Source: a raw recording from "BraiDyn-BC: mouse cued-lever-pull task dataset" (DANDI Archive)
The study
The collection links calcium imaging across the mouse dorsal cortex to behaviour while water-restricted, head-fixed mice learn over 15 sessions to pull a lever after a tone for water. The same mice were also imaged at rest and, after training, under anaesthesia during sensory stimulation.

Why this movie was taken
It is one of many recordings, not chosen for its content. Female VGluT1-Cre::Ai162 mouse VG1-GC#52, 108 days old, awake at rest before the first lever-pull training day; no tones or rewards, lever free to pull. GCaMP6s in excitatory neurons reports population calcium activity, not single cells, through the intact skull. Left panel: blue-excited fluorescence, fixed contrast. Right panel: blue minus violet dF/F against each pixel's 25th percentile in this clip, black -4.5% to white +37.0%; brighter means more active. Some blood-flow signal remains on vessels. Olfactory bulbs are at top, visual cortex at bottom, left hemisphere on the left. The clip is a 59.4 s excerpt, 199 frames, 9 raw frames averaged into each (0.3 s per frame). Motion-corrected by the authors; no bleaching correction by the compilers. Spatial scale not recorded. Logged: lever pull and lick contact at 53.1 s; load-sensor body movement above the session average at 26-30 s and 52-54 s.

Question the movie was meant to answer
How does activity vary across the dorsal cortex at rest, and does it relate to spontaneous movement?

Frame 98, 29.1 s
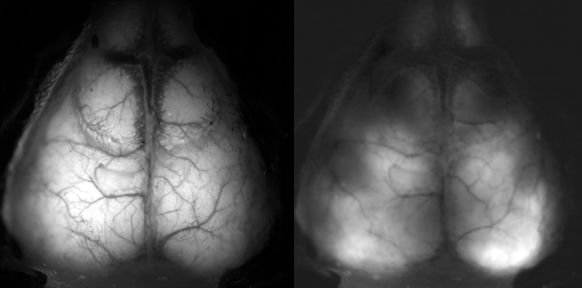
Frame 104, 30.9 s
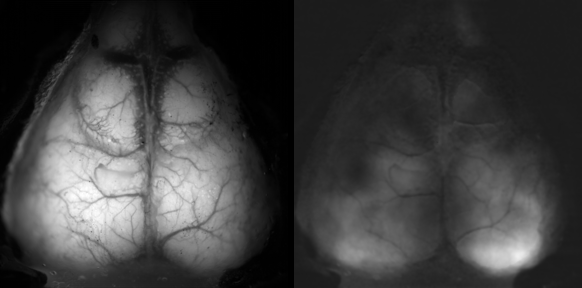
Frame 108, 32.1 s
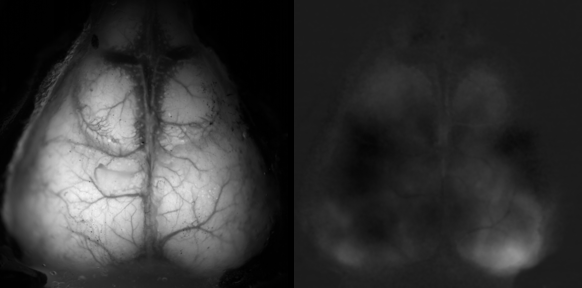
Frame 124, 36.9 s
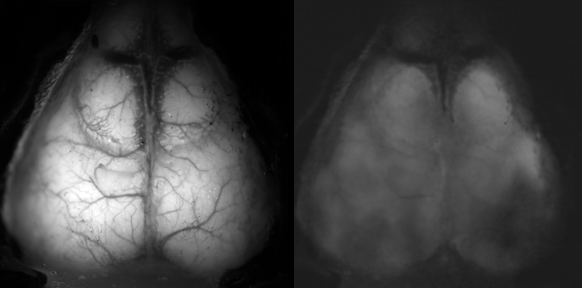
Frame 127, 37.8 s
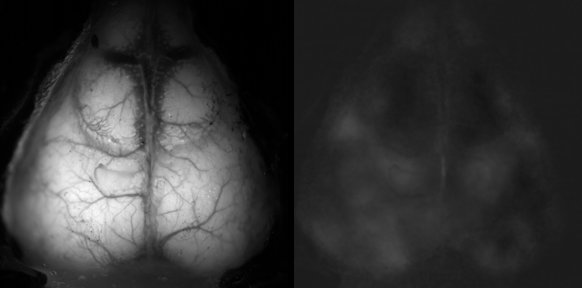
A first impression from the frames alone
Primary sensory areas form paired silent islands inside an active association network a few seconds after movement. Seen: at 33.9 s, about 4 s after the first logged movement ends, three paired low patches appear together. They lie over probable whisker cortex, limb/trunk cortex and the visual core, while the strips between them, the retrosplenial and midline cortex, frontal cortex and the posterior visual rims are raised. By 35.4 s only the limb pair remains sharply low. The notes treat the limb patches and the visual rims as separate features. This frame suggests one rule: primary sensory areas are withheld while higher-order and association areas are active. Established: association networks resembling a default mode have been described in mice. Inference: a brief state in which first-order thalamic drive is low while higher-order thalamic or cortico-cortical drive continues. Amplitudes are small and area borders are not mapped, and uneven blood-volume recovery after movement could imprint a similar mosaic.

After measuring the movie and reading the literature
Three paired quiet patches in a resting cortex
For about one and a half seconds, a few seconds after one mouse moved, three matching pairs of brain-surface patches (probable whisker, limb and central visual areas) were less active than the cortex around them; the signal is real but was clear in one event only, and is more probably separate sensory patterns overlapping than one sensory switch-off.

First, what could not be tested: area borders (no atlas or sensory maps here), the recorded violet channel (reconstructed only), and any mechanism. The count is one clear event, after one of two movement bouts, in one mouse; repetition came out mostly negative.

About four seconds after this resting mouse stopped moving, three mirror-image pairs of patches were less active than the tissue around them. That observation is sound. Over frames 113-117 they lie over probable whisker, limb/trunk and central visual cortex, 1.9 to 3.1 percentage points below their surrounds in f113-114, several times noise. Removing ring parts near other islands leaves the event intact, and alone at that depth in the clip. The patches are in raw blue fluorescence and not, as a mosaic, in reconstructed violet, so they are mainly calcium, though violet gives up to 38% of whisker depth. Seed maps place each in a functional module. Averaging to 0.3 s can blur timing but not create the pattern.

Three parts of the reading change. The patches are not silent but near their own clip baseline. They do not switch together: whisker cortex was relatively low throughout the movement, visual followed, and limb, strongly active in movement, flipped last. The rule is not clean: an anterolateral strip that is probably also primary somatosensory is bright.

Is it one state? Evidence is mixed. The deepest coincidence exceeds random layouts (p 0.033, positions chosen from that frame); the number of frames does not (p 0.14); circular shifts give p 0.05. The association-minus-island index peaks here. Against this, away from movement the modules are nearly uncoupled (-0.17 to +0.08), and their whole-clip opposition is produced by movement, so it is not evidence either way. Most of the map is rebuilt from components seen at other times. It did not follow the second bout; weaker versions occur without recent movement. Of five further movies, one has a look-alike frame that is weak, partly violet-derived and at chance in the automatic test.

I commit (about 60%) to overlap of separately evolving sensory modules; a coordinated state remains at about 20%. The source passages read do not describe it. The nearest opened paper, PMC10592480, separates post-locomotion states by averaged correlations; what is left is one momentary map. Two relevant papers could not be opened. Counting it across all rest sessions with atlas, sensory maps and violet data is the next step.

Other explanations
1. One coordinated state, primary sensory withheld and association cortex active (as proposed), about 20%. For: six sharp islands with raised retrosplenial, frontal and border strips; deepest coincidence p 0.033; a look-alike frame in another mouse. Against: near-zero coupling at rest; an active anterolateral strip that is probably primary; 1 of 2 bouts; no clear repeat in 5 movies.
2. Post-activation depression or calcium undershoot in movement-driven areas, about 10% alone. For: limb and visual were strongly driven. Against: whisker was least driven and is also low; limb islands at 21.3-22.5 s with no logged movement.
3. Uneven blood-volume recovery, about 5% as the whole cause. For: violet gives up to 38% of whisker depth. Against: all six are in raw blue; reconstructed violet lacks the mosaic. The reconstruction uses an 8-bit panel.
4. Processing, about 5%. Averaging 9 raw frames (0.3 s) and slow GCaMP6s can blend successive patterns, so simultaneity below about a second is not established, but cannot create five consecutive frames of localized islands. The 25th-percentile baseline is specific to this excerpt and could shift an area by a constant, so 'near baseline' is relative; it cannot make islands appear at f112-113 and dissolve by f119. Subtraction is excluded as sole cause by raw blue. The excerpt is about a tenth of the session, so frequency is unknown. Two-dimensional view through skull mixes depths and blurs edges.
5. Saturation: left panel 0.09%, right clipping 0.3% of pixels over the clip. Drift and focus were not measured separately; nothing visible.
First- versus higher-order thalamic drive cannot be tested here.

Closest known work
Nearest opened: PMC10592480 (keyword passages): pan-cortical neuronal imaging in behaving mice with separate locomotion-offset, initial-rest (10 s after) and prolonged-rest states, and hindpaw plus initial visual activation in locomotion. Same: regional patterns depend on time since movement. Differs: 10 s correlation windows and averages. Left as new: only a single seconds-long six-island map in one event, not a rule.
PMC10120783 (keyword passages): anterior M2 stays elevated 3 s after spontaneous stopping; motorized stopping drops below rest. Same: frontal activity after stopping. Differs: averages, locomotion.
PMC10764905 (keyword passages): resting calcium networks include visual, somatomotor, retrosplenial-centred and barrel or upper-limb communities. Same: modular networks. Differs: not momentary.
PMC11116703 (keyword passages): somatosensory, retrosplenial, parietal and visual components; rich awake repertoire.
PMC12358812 (keyword passages): GABA maps across states; no such pattern in what I read.
PMC3220684: abstract opening only, default-mode-like connectivity in awake rodents.
PMC8150331 and PMC9201596, on the mouse default mode and locomotion networks: not openable.

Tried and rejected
Blood mosaic: not in reconstructed violet. Baseline or display artefact: rejected by frame-to-frame change and raw blue. My own first argument, that whisker and limb are intrinsically opposed: withdrawn; -0.59 falls to +0.08 away from movement. Ring contamination from neighbouring islands: tested with reduced rings; the event stands. Automatic hits in rec_16130853: gradient or clipping by eye. A small paired frontal low (-0.5 to -0.8 points): too near noise. Uniqueness of the map: 8 components learned from frames outside f109-121 rebuild 76% and 20 rebuild 90% of it, so it is largely a mix of common patterns. Atlas registration: not possible.

